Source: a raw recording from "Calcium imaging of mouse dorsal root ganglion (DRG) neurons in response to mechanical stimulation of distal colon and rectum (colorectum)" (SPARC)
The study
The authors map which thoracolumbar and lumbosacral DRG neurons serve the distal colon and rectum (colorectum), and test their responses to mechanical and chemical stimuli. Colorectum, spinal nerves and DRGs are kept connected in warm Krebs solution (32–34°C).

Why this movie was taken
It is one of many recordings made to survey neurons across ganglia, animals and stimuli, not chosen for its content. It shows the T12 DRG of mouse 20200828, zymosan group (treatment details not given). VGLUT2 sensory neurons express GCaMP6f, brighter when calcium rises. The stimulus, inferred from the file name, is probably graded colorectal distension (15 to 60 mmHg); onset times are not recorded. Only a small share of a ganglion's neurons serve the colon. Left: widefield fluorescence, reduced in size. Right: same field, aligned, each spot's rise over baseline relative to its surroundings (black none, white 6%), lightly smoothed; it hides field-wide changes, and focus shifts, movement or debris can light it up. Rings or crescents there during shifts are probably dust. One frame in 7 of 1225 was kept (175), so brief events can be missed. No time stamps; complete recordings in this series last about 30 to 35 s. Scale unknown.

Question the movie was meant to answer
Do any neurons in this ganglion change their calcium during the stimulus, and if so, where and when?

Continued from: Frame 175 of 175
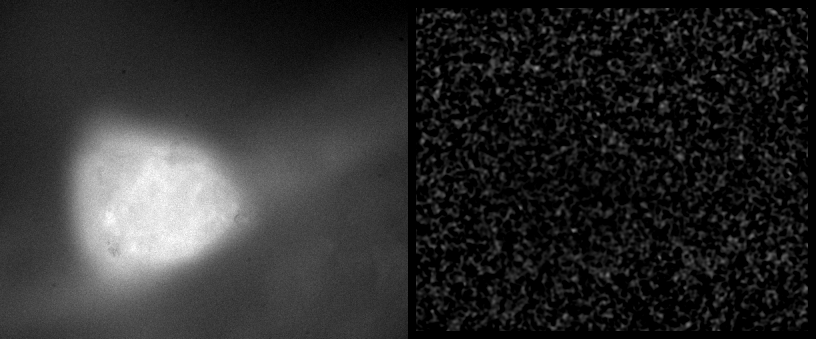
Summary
Sensory neurons of the T12 ganglion can carry signals from colorectum to spinal cord. In other work, gut stretch triggers spikes that can invade the soma and admit calcium, brightening GCaMP6f. Times assume a 30–35 s recording.

The ganglion was pulled out of place four times, each time further (relative sizes about 1, 1.3, 1.6 and 2.1), for 4 to 5 s each with pauses of about 1.5 s. This is probably graded distension: earlier work used four 5 s steps from 15 to 60 mmHg [PMC6513768], another recording of apparently the same ganglion shifts on the same schedule, and an L6 neuron in this series fires during the matching intervals. The pulls ran from about frames 8–31, 40–64, 73–97 and 105–129.

No resolvable T12 neuron brightened and held through any step. A patch toward the nerve-side border flared at several starts and releases, but with an equally strong dark partner that changed sides, so a surface strand or tissue swinging with the pull explains it better than firing. About 1 s after the last release, a neuron near the border, beside the lower bright soma, probably fired one short burst that faded in place over about 2 s. The ganglion ended quiet.

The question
Partly, and weakly. One neuron near the border probably changed its calcium at frames 134–146, peaking at about 2% near frame 137, after the fourth probable distension step had ended. It rose once, and a focus change remains possible. The nerve-side patches (frames 40–44, 64–69, 73–77, 97–101 and 106–108) follow tissue movement. The pinpoint flecks, as in frame 107, are probably dust.

During the steps no resolvable soma held a rise of 1%, whereas the L6 neuron held 5 to 10%. The movie therefore argues against a sustained distension response in resolvable somata. It does not exclude deep, weakly firing or distension-insensitive afferents, or bursts falling between kept frames. The stimulus times come from tissue movement, not a pressure record.

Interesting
1. The border neuron's single rise came after the highest step, not during it. It could be driven by recoil or contraction of the emptied gut, or be spontaneous; I have low to moderate confidence that it is neuronal. Another recording of apparently the same ganglion, at a different focus, also shows a few compact rises soon after its last step. Repeated distensions with a pressure trace, gut video and retrograde colon tracing would test an after-response.

2. The ganglion's displacement grew with each step, so the gut or nerve probably tugs it mechanically. I am fairly confident, because the schedule recurs between recordings. It offers an indirect stimulus clock, but also creates false responses at step edges. Distending the gut with the nerve cut, leaving the mechanical attachments, or after silencing spikes with tetrodotoxin (some nociceptors have resistant channels), would separate movement from firing.

3. A few somata stayed brighter than their neighbours without detectable transients. They may hold more indicator, have higher resting calcium, lie nearer focus or be unhealthy; steady firing is possible but seems less likely. I am confident of the steadiness, not the cause. A calcium-insensitive reference dye, a viability stain and a final high-potassium challenge would help distinguish these.

